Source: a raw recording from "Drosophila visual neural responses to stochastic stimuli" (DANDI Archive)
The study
The authors altered ion channel expression in single neuron types of the fly's motion-detection circuit, to ask how the timing of excitatory and inhibitory inputs relates to the speed tuning of the direction-selective T4 (light-edge) and T5 (dark-edge) cells. Living flies viewed visual stimuli while neurons of the optic lobe were imaged by two-photon microscopy.

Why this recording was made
It is one of many in the collection, from a female control fly with no manipulation listed; other flies carry RNAi against the calcium channel cacophony in Mi4. Mi4 neurons, inhibitory medulla inputs to T4, express GCaMP6f (brighter as calcium rises; 930 nm excitation). There is one grey fluorescence panel. The clip runs 0 to 59.69 s in 195 frames, about 0.31 s apart, each averaging 4 raw frames, so faster changes are blurred. Times assume the stated 13 Hz; the series header says 3 Hz, taken to be an error. It is an excerpt (raw frames 1069-1848 of 11369), not chosen for its content. The stimulus during it is not stored. Frames appear already motion-corrected, which can leave black margins and jumps; bleaching is uncorrected. Smoothing is 1 px and contrast fixed. Horizontal stripes or uniform flicker are probably stray stimulus light. Scale is not recorded; the picture may be rotated or mirrored.

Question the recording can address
Does Mi4 fluorescence change over the minute, and if so where, when, and together or separately across the field?

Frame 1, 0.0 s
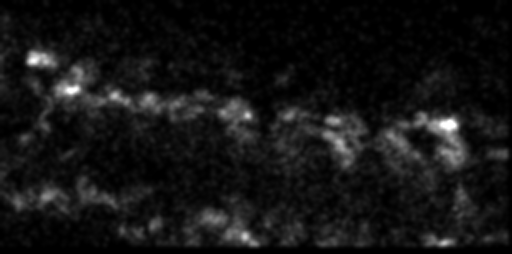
Mi4 neurons are columnar cells of the fly medulla, one to a column in electron-microscope reconstructions, and they are among the GABA-positive cells that synapse on the base of T4 dendrites in layer M10 [PMC5435463, PMC6338461]. Elsewhere, the Mi4 membrane potential follows local brightness [PMC8891015], and Mi4 receives no direct lamina input, so its inhibition probably arrives late [PMC6338461]. Calcium entering through presynaptic channels such as cacophony drives vesicle fusion [PMC7655108], and the delayed inhibition that follows, on one side of the T4 dendrite, is thought to help set T4's direction selectivity and preferred speed. In this unmanipulated female, GCaMP6f reports the normal calcium level against which flies with cacophony knockdown can be compared.

Here the Mi4 arbors form two layers: a beaded upper band, probably successive columns, and a fainter, patchier lower band cut by the field edge. The brightest arbors mark what I will call the near end; toward the opposite, far end a thin neurite descends from the upper band. The sparsely lit gap between the bands fits layers where Mi4 branches little. Which band is the proximal output layer is not certain.

Mi4 arbors differ in brightness, with a few standing out at the two ends of the upper band. That could reflect higher calcium, more indicator, or more membrane in focus; only change over time can tell.

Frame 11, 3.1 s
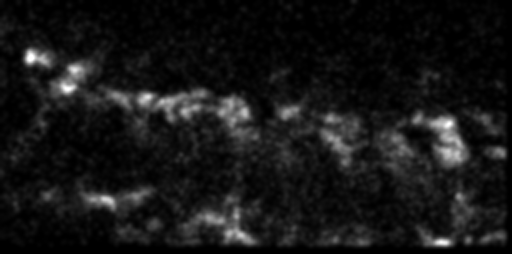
Mi4 arbors do not brighten or dim together over these three seconds. Most hold steady until about 2 s. Then neighbouring columns in the middle of the upper band become brighter, as does a short stretch of the lower band. Meanwhile the adjacent lower arbors toward the far end lose about half their signal, the thin descending neurite fades with them, and the brightest spot, at the near end, dims while the arbor just beneath it brightens.

A calcium rise should brighten an arbor without redrawing it, yet here the outlines change too: the lower stretch becomes a sharp strand, and a slender upright branch appears in the lower band by 3.1 s. The likelier cause is therefore a small movement of the brain through the focal plane, which in-plane motion correction cannot undo. Column-by-column calcium signals may be mixed in, since each Mi4 cell sees its own patch of visual space, but this interval does not separate them from that movement.

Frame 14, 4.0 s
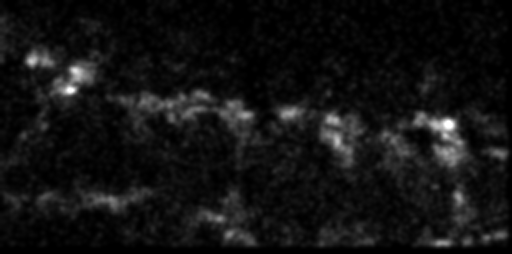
Mi4 arbors dim across much of both layers here, undoing most of the change that began around 2 s. The middle columns of the upper band lose about a third of their signal, the sharp strand in the lower band and the arbors beside it fade to a diffuse stretch, the slender upright branch weakens, and by 4.0 s the outermost far-end arbor has dropped by about a third as well. The bright spot at the near end recovers by 3.4 s while the arbor beneath it weakens.

The order is uneven: the near-end spot and lower strand change by 3.4 s, while the middle columns and the outermost far-end arbor drop most clearly by 4.0 s. The inner far-end arbor hardly changes. A decaying calcium signal could contribute, since GCaMP6f falls over hundreds of milliseconds. Calcium alone would not readily explain why fine branches come and go from focus within a second, so the brain moving back through the focal plane remains the simpler account.

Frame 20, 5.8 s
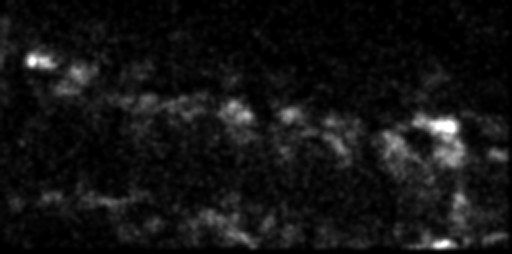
Mi4 arbors pass through a brief, widely shared dip and then part company. At 4.3-4.6 s the outermost far-end arbor, the arbors around an unlabelled gap at the near end, the upright process below that cluster and the middle of the lower band are all near their faintest so far. The near-end cluster then builds until 5.8 s while largely keeping its outline, the upright process returns with it, and a lower-band spot beneath strengthens from 4.9 s. Graded depolarization spreading through a columnar Mi4 cell could raise calcium in both layers, so a local response is plausible here, though nothing shows that these pieces belong to one cell.

Elsewhere, neighbours move in opposite directions: at the far end, the outermost arbor rebuilds as the adjacent one fades. The mid-band stretch goes on dimming, and the lower strand sharpens briefly before weakening. Slow tilt or drift through focus probably contributes to both the dip and the mosaic that follows it, but different visual input to each column could also produce this pattern; without the stimulus, the two remain unresolved.

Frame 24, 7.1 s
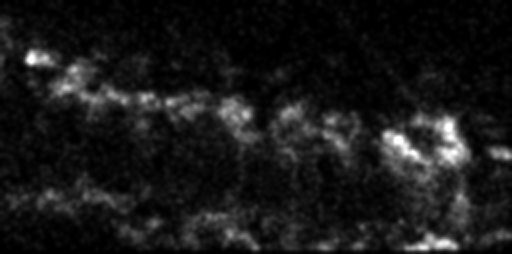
Mi4 arbors brighten along much of the upper band here, the nearest thing so far to a shared rise, although not every part joins in. The far-end arbors become linked by a beaded strand that emerges gradually and is clearest from 6.8 s. In the cluster around the unlabelled gap, the wall facing the middle of the band stays faint until 6.8 s, then brightens abruptly by 7.1 s. The opposite wall strengthens more moderately, while the arm across the top fades.

GCaMP6f can rise within one such step, so calcium entry into a newly depolarized Mi4 arbor is possible. However, the fading arm, the newly resolved strand and the more open shapes of the mid-band arbors favour tissue moving into focus, with any calcium signal superimposed. The lower band shows no matching general rise: its bright spot below the cluster widens, but that spot lies at the field edge, where a small shift could expose more arbor. Whether the bright wall decays in place or its outline changes again will help separate these causes.

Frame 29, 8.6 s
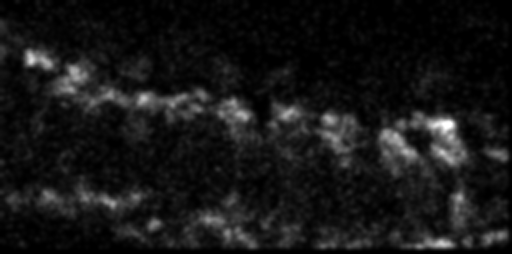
The Mi4 arbor beside the unlabelled gap, on the side facing the middle of the band, goes through a brief rise and fall, the best candidate so far for a calcium transient in one column. It peaks at 7.4 s, falls steeply by 8.0 s, then pauses before reaching its dimmest at 8.6 s, some 40% below its peak. It stays largely in place as it dims, which suits calcium clearance after a short depolarization, with GCaMP6f unbinding adding to the delay, but does not prove it.

The opposite wall follows only in part. Its upper corner stays bright or strengthens, while its lower part declines alongside, more slowly, losing about a third by 8.6 s. Any calcium signal is therefore not shared across the whole cluster, yet not confined to one arbor either. The arm across the top is clearer again from 8.0 s, and the decaying wall loses its sharp core, so a focus shift still contributes.

Elsewhere, the far-end strand persists with only modest flicker, so most Mi4 columns show no matching decline.

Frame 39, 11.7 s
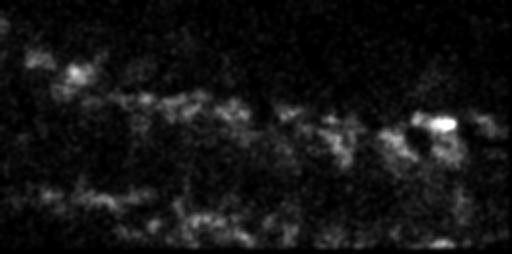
The Mi4 arbors on either side of the unlabelled gap take turns being bright, which argues against a calcium rise shared by the cluster. The wall facing the middle of the band dims at 9.5 s as the opposite corner flares. The wall then recovers to a bright streak at 10.2-10.8 s while the corner is weaker, and by 11.7 s the corner flares again as the wall fades. The arbor just below the corner does not flare with it, so any calcium rise there would have to be confined to a small compartment. Tissue rocking through focus is the simpler explanation.

Elsewhere, the upright process below the cluster has faded by 11.7 s, as has the outermost far-end arbor, though its neighbour stays bright. At the near edge, one short process fades while another emerges above it. A slender lower-band branch also resolves, clearest at 10.8 s. Such exchanges suggest a changing plane, although column-specific visual responses could still be superimposed.

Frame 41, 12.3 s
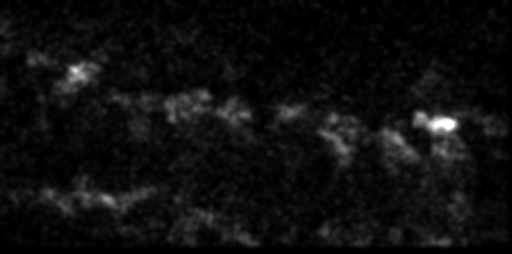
Mi4 arbors dim across much of the field, but unevenly, so a drop in calcium shared by all columns is not the best reading. The middle of the lower band loses most: its beaded arbors weaken at 12.0 s and are only a faint haze by 12.3 s, along with the short upright process at their side. The neighbouring lower strand toward the far end persists and even shows a little more of its branching. Falling calcium could dim the middle arbors this fast, but their lost detail beside a preserved strand again suggests tissue tilting out of focus.

The flared corner beside the unlabelled gap stays bright throughout while the arbor below it fades. Sustained calcium in a small Mi4 compartment is possible, as is a dense varicosity remaining in focus; its brightest part looks clipped, which could hide modest change. The wall facing the middle of the band holds until 12.0 s, then weakens, so the two sides still do not change together.

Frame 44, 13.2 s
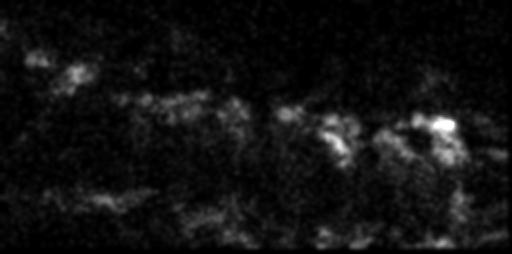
Mi4 arbors in two columns near the unlabelled gap brighten, while the wall between them gains little lasting signal, so this is not a rise shared by the cluster. The arbor below the persistently bright corner strengthens from 12.6 s, with the upright process beneath it. The neighbouring arbor toward mid-band first dims, then brightens abruptly at 12.9 s along one diagonal strand and stays bright. Parts stacked in one column rising together would suit a depolarized Mi4 cell carrying calcium into both layers, though their continuity is not shown.

Focus still competes with that reading: the brightened arbors also gain sharper internal detail, and at the nearby field edge one short process fades as another appears below it. At the opposite end, the outermost arbor recovers as its neighbour weakens.

The lower strand that outlasted the 12.3 s dimming fades sharply at 12.6 s and only partly recovers, so the earlier contrast with the middle arbors was partly a difference in timing.

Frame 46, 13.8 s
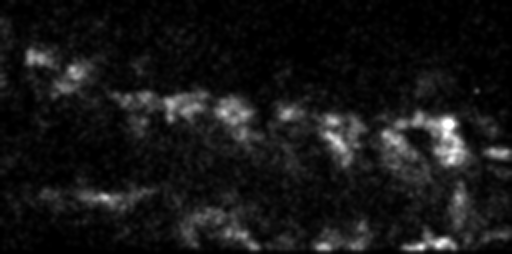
Mi4 arbors now brighten almost everywhere, the most widely shared rise so far: both far-end arbors, the mid-band columns, the near-end arbors and the lower band all gain signal, and the corner beside the unlabelled gap is the main exception. Two neighbouring mid-band arbors toward the far end gain most of their signal by 13.5 s, and a small extension below one of them resolves into a separate patch by 13.8 s. Middle arbors of the lower band re-emerge as a loose arch, with brighter pieces along the field edge. Calcium entry into both layers of many depolarized Mi4 cells would fit this spread, but the new outlines indicate that different membrane is also coming into focus.

Around the gap, the wall facing mid-band strengthens and the arbor below the bright corner gains, while the corner itself shrinks to a compact spot. The diagonal strand in the next arbor, which brightened at 12.9 s, softens slightly. At the nearby field edge a short process brightens as tissue shifts into view there. A joint return of the tissue into focus is thus as good an explanation as a common calcium rise.

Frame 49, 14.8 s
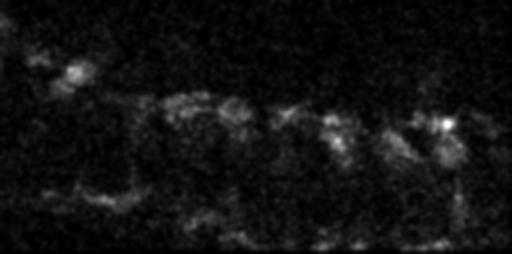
Mi4 arbors reach a shared peak at 14.2 s, one of the two brightest moments so far, and then begin to dim together as the fly's surroundings apparently change. The near-end column stands out: the arbor below the bright corner flares, the upright process beneath it brightens, and a faint thread nearly joins them. A depolarized Mi4 cell would carry calcium into both layers like this. But mid-band columns, the outermost far-end arbor, the diagonal strand and lower-band arbors peak with it; the wall facing mid-band holds level and the corner does not rise, so the peak is broad rather than confined to one column.

From 14.2 to 14.8 s the faint background rises by more than half in unlabelled areas far from any arbor, too evenly to be Mi4. It is probably stray light from the display coming on or brightening. The arbors were already climbing before it and fall during it. By 14.8 s the near-end arbor has lost over half its flare and most other arbors have dimmed. GCaMP6f decay fits that pace, but focus changes too: the short process at the near edge fades, and a thin neurite emerges toward the far end, apparently linking the two layers.

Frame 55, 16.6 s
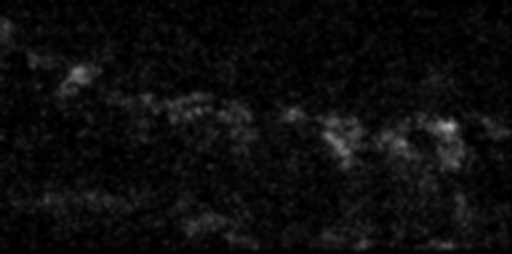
Mi4 arbors dim across both layers, the most widely shared change so far, and it follows directly on the rise in stray light. Between 14.2 and 16.6 s the corner beside the unlabelled gap, the arbor below it, the mid-band columns, the far-end arbors and the lower band lose roughly half to three quarters of their signal; the background stays raised, so neither laser power nor detection has simply dropped. The corner falls sharply by 15.1 s, while the inner far-end arbor and mid-band columns fade to about 16.0 s.

Mi4 depolarizes to brightening in other work, so a brighter display should not by itself lower its calcium; inhibition from the receptive-field surround is one possibility. In another control fly of this collection, a similar light step is followed by a fall of only about 10%.

Focus loss probably contributes strongly. The lower far-end strand breaks up by 15.4 s into a broad haze, and the thin neurite apparently linking the layers disappears with it. A fly moving as the display changes would explain that too. The diagonal strand declines less than most and briefly recovers at 16.0 s, so the fall is not uniform, but it is shared.

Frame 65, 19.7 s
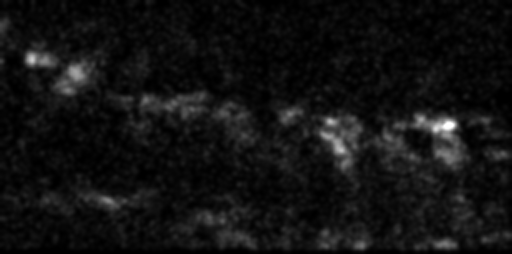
Mi4 arbors stay dim until about 17.5 s, then recover in a staggered and incomplete way. The near-end arbors come back most: the diagonal strand brightens first, by 18.2 s, and the corner beside the unlabelled gap wavers, then climbs to a flare at 19.4-19.7 s, when the arbor beneath it also strengthens. By 18.8 s the two far-end arbors and parts of the lower band follow, but mid-band columns and the middle of the lower band regain well under half of the level they had at 14.2 s. The reversal means bleaching did not cause the preceding decline at the near end; for the arbors that stay dim, a lasting shift of the plane or lower calcium is likelier than bleaching, since the loss was abrupt.

The stray light starts to flicker from frame to frame at about 18.8 s, probably as a changing stimulus begins, so renewed depolarization reaching neighbouring columns at different times is possible. But the diagonal strand had already brightened.

Focus again competes with that reading. The lower far-end haze tightens back into a sharp strand, and the wall facing mid-band gains no lasting signal and is weak by 19.7 s. Even this broad rise is not a uniform Mi4 calcium increase.

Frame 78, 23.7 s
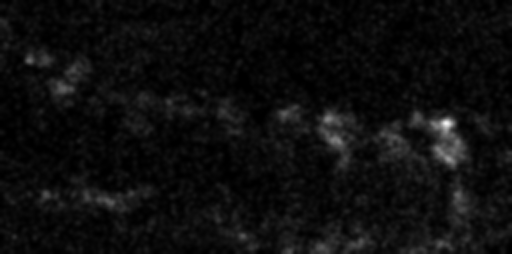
Mi4 arbors brighten nearly everywhere at 20.9-21.5 s, the strongest shared rise since the decline. The near-end column again brightens across its layers: the corner beside the gap, the arbor below it and the upright process beneath are all stronger by 20.9 s, and the process has largely faded by 22.5 s, as expected if depolarization opened calcium channels throughout a cell that then cleared the calcium. But the rise is not that column's alone. The wall facing mid-band and the outermost far-end arbor brighten with it, the diagonal strand follows at 21.5 s, and even the inner far-end arbor gains a little.

So wide a rise, seen while the stray light is flickering, could come from visual input common to many columns. It could equally come from tissue returning to a plane that catches more of these arbors, and a thin link resolving beside the diagonal strand at 21.5 s points that way.

Most upper arbors then dim by 23.7 s, yet the lower far-end strand, nearly lost at 22.5-23.1 s, returns. That opposition favours focus over a shared calcium drop.

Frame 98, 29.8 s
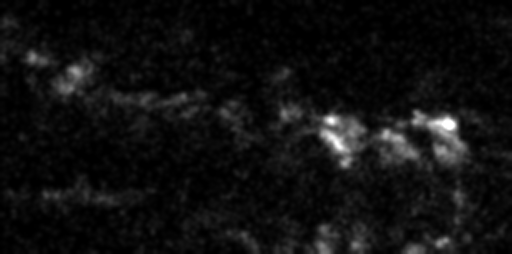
Mi4 arbors in three neighbouring near-end columns finish this interval brighter together. Between 28.9 and 29.8 s the diagonal strand, the wall facing mid-band, and the corner with the arbor below it all strengthen, as do lower-band spots nearby, and the inner far-end arbor gains more modestly. The stray light, steady since about 24.5 s, begins to flicker again at 29.2 s, so a stimulus depolarizing several Mi4 cells together is a fair candidate.

The route there was not shared. The corner disappears by 24.6 s while the arbor beneath remains; the diagonal strand peaks at about 26.2 s and fades by 26.8 s. Then, in a single step at 27.1 s, the corner returns at nearly twice its brightness as the arbor below, the wall and the strand all dim. Half a cluster cannot readily swap with the other half by calcium in 0.3 s; a small jump of the focal plane would do it, with the corner a dense varicosity at a different depth. That weakens my case for a calcium rise throughout one near-end cell.

The lower far-end strand sharpens with that jump and fades again as a thin mid-band strand and a faint patch above the band resolve. Tilting tissue therefore remains a strong alternative even for the final rise.

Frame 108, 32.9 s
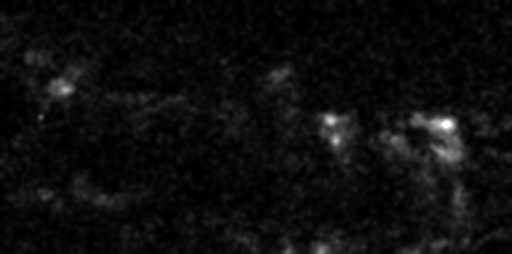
The Mi4 columns that had just brightened together peak at 30.2 s and then dim together, though by different amounts. The arbor below the corner flares last, at 30.2 s, with the upright process beneath it, and nearly every other measured arbor is raised at that moment. By 31.7-32.0 s the diagonal strand has lost more than half of its peak, the wall facing mid-band and the arbor below the corner some 40%, and the corner about a quarter. A response shared by several neighbouring Mi4 cells, followed by clearance, would look like this, and the stray light is flickering throughout.

The details are less simple. The strand's decline over more than a second is slow for GCaMP6f unbinding alone, so gradual repolarization with continuing calcium entry could contribute. Yet by 32.9 s it has given way to two round spots, the upper one nearly as bright as at its peak. Residual calcium in varicosities could leave such spots, but a spot that outlasts the strand better suits a focus shift. A faint patch above the upper band also grows as mid-band strands are lost.

The corner and the arbor below recover partly by 32.9 s while wall and strand do not, so after the shared peak the columns separate again.

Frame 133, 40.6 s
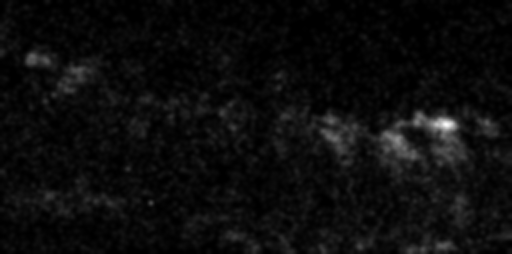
The near-end Mi4 column brightens through both layers once more, most strongly at 36.0-36.9 s, when the corner, the arbor below it, the upright process and the lower-band spots beneath are all strong. Depolarization spreading through one cell, admitting calcium throughout, would fit. The rise is again not confined to that column: the inner far-end arbor and mid-band beads also strengthen. The stray light is steady from about 34 to 39 s, unlike at the 21.5 and 30.2 s rises, so such rises do not need a flickering stimulus; a moving pattern of constant brightness could still drive them. By 38.2 s the near-end parts have dimmed, but at 39.4 s the corner recovers while the arbor below stays weak, so the compartments do not remain coupled.

In the neighbouring column, the two round spots give way to the diagonal strand by 35.4 s. That exchange favours a return of the earlier focal plane over calcium persisting in varicosities.

Mid-band arbors stay visible at 39.4 s but are mostly lost by 40.6 s, as the wall facing them strengthens slightly. Mi4 therefore shows no uniform calcium fall; drifting focus with local calcium signals superimposed remains the best reading.

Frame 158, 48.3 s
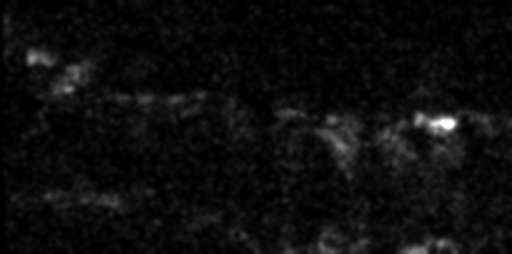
Mi4 arbors around the gap brighten in turn rather than together, again arguing against a calcium rise shared by neighbouring columns. The wall facing mid-band fades, then peaks at 44.3 s. The diagonal strand follows, strongest at 47.1-47.4 s, when the outermost far-end arbor also rises to a short peak, while the corner weakens to 45.8 s and then climbs to a compact flare at 48.3 s. Each Mi4 cell could be depolarizing as its own patch of visual space brightens, but this order crosses the columns back and forth, so it does not suit a single edge sweeping past. The stray light stops flickering at about 44.5 s, so most of this sequence runs without any visible change in display brightness.

The near-end column also comes uncoupled. Its lower-band spots stay bright while the corner dims, and the final flare comes without the arbor below or the upright process, which weakens the case that the earlier rises in both layers were depolarization of one whole cell.

Meanwhile, mid-band haze gradually tightens into a thin beaded strand by 48.3 s. Shifting focus remains the simplest cause, with local calcium signals possible.

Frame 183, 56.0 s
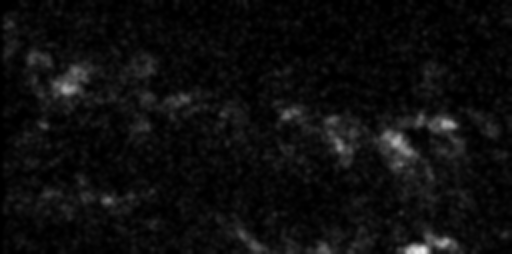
The near-end Mi4 spots in the lower band become the brightest arbors in the field, the largest change here. They about double between 50 and 52 s, stay high to about 54 s and lose some 30-40% by 56.0 s. The stray light flickers over nearly the same time, 48.3-53.8 s, so a visual response in these columns is possible; but the spots lie on the field edge, where a small shift exposes more arbor.

Around the unlabelled gap, brightness changes hands. At 48.9-49.5 s the corner collapses to a soft patch while the wall facing mid-band and the diagonal strand begin to strengthen. All three are bright together around 50-51 s, then the corner stays bright to 54.8 s while wall and strand soften. At 56.0 s the corner falls by half as the wall, but not the strand, brightens again. Mi4 receptive fields have antagonistic surrounds in other work, so neighbouring columns could carry opposite calcium changes. However, a slender lower-band branch and faint patches above the upper band also appear by 56.0 s, while the far-end lower strand has come and gone, as expected if tissue is rocking through focus.

The lower-band spots and the corner decline together after 54 s, but the arbor between them stays dim throughout, so one cell's calcium rising and falling in both layers remains unsupported.

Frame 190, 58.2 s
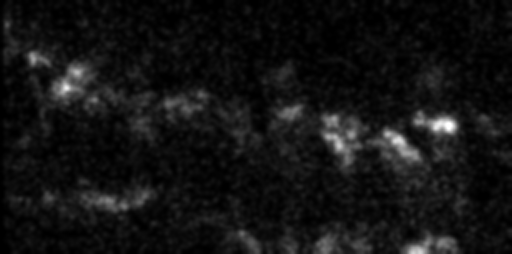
Mi4 arbors on both sides of the unlabelled gap finish this interval bright together, so the opposition in the last note is not fixed, and the antagonistic-surround reading loses support. They arrive separately, however. The wall facing mid-band fades from 56.3 s and is faintest at 57.2 s, while the corner is already building toward its peak around 57.8 s. The wall then recovers, and the diagonal strand in the next column sharpens most by 58.2 s. Staggered depolarization of neighbouring Mi4 cells, each admitting calcium as its own patch of visual space brightens, could produce this sequence.

The arbor below the corner stays dim, and the near-end lower-band spots weaken at 56.6-57.5 s as the corner rises, so a calcium rise throughout one cell remains unsupported. The far-end lower strand emerges from haze by 57.5 s and then widens into an arc, while the outermost far-end arbor recovers. Tissue returning toward focus probably drives much of this wide but uneven rise, with local calcium signals still possible.

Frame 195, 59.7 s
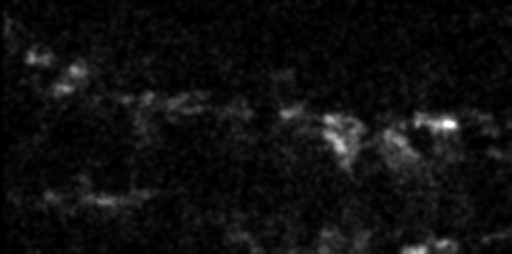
Mi4 arbors that had just become bright together separate again, so that state did not mark a lasting shared calcium rise. The wall facing mid-band loses about a third of its signal by 58.5 s and stays soft. The diagonal strand in the next column dims slightly with it, then flares at 59.1 s, just as the corner across the gap dips, and fades over the next 0.6 s while the corner recovers. The strand keeps its course as it decays, so brief calcium entry into one Mi4 arbor followed by clearance is plausible. The corner's dip and return in the same frames leaves a small rock of the focal plane as an alternative.

The inner far-end arbor meanwhile dims and breaks into two spots, the lower far-end arc thins to a straight strand, and a beaded mid-band strand resolves, all better explained by shifting focus.

Over the minute, many Mi4 arbors share a few broad rises and one large, lasting fall that begins as the stray light steps up near 14.3 s; between these, neighbours brighten and dim out of step. Tissue movement probably accounts for much of it. Visual responses may be superimposed, but without the stimulus itself or a calcium-independent marker they cannot be isolated.

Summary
Mi4 cells are columnar medulla neurons that, in other work, depolarize to local brightening and release GABA onto the base of T4 dendrites [PMC8891015, PMC6338461]. Here their arbors form two layers, and the largest event is a fall. After a shared peak at 14.2 s, most arbors in both layers lose roughly half to three quarters of their fluorescence within about 2.5 s. It begins as the faint background steps up by more than half between 14.2 and 14.8 s, probably display light. Near-end arbors recover repeatedly, but mid-band and middle lower-band arbors stay at about 25-40% of their earlier level, so this is not gradual bleaching. Broad rises follow at 21.5, 30.2, 36.6, 47.4 and 58.2 s, strongest at the near end. Between them neighbours exchange brightness, as in the wall's rise at 7.1-7.4 s and fade by 8.6 s, or the diagonal strand's flare at 59.1 s. Outlines often change with brightness, so tissue movement through focus probably contributes much, with calcium signals superimposed.

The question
Partly. Mi4 fluorescence clearly changes, in both layers and from end to end, over a fraction of a second to many seconds. It changes both together and separately. Arbors tend to rise and fall together: brightness is positively correlated between every measured pair over the minute. Neighbours still diverge for a second or so, as across the gap at 9.5-11.7, 49 and 59.1 s, but over the whole minute the two sides of the gap are not opposed. The stray light gives a rough stimulus record: steady and low to 14.2 s, then raised, flickering at about 19-24, 29-34, 39-44 and 48-54 s. Other control flies show the same cycle of about 10 s. The broad rises at 21.5 and 30.2 s fall within flicker and the other three outside it, so no arbor is reliably locked to it. What the movie does not show is how much is calcium. In another control fly a similar light step is followed by a fall of only about 10%, and here strands blur, sharpen and exchange places, so neither the large fall nor any rise is secure as a calcium signal.

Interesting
1. The fall begins as display light apparently comes on, although Mi4 depolarizes to brightening. Surround inhibition could lower its calcium, or the fly may have moved. I favour movement for most of it, with moderate confidence; a calcium-independent red marker and repeated full-field light steps would decide.

2. The corner beside the gap is bright for most of the minute but vanishes at 24.6-26.8 s and returns in one 0.3 s step, as the arbor below dims. It is probably a dense varicosity at another depth rather than a compartment with its own sustained calcium. Confidence is moderate; co-expressing tdTomato and imaging volumes would test it.

3. A thin neurite apparently links the two layers toward the far end at 14.8 s. It may be the axon of one Mi4 cell, which would allow comparison of distal and proximal calcium within a cell. Confidence is moderate that it is a neurite, low that it joins these arbors. Sparse labelling with a z-stack, then single-column stimulation, would test this.

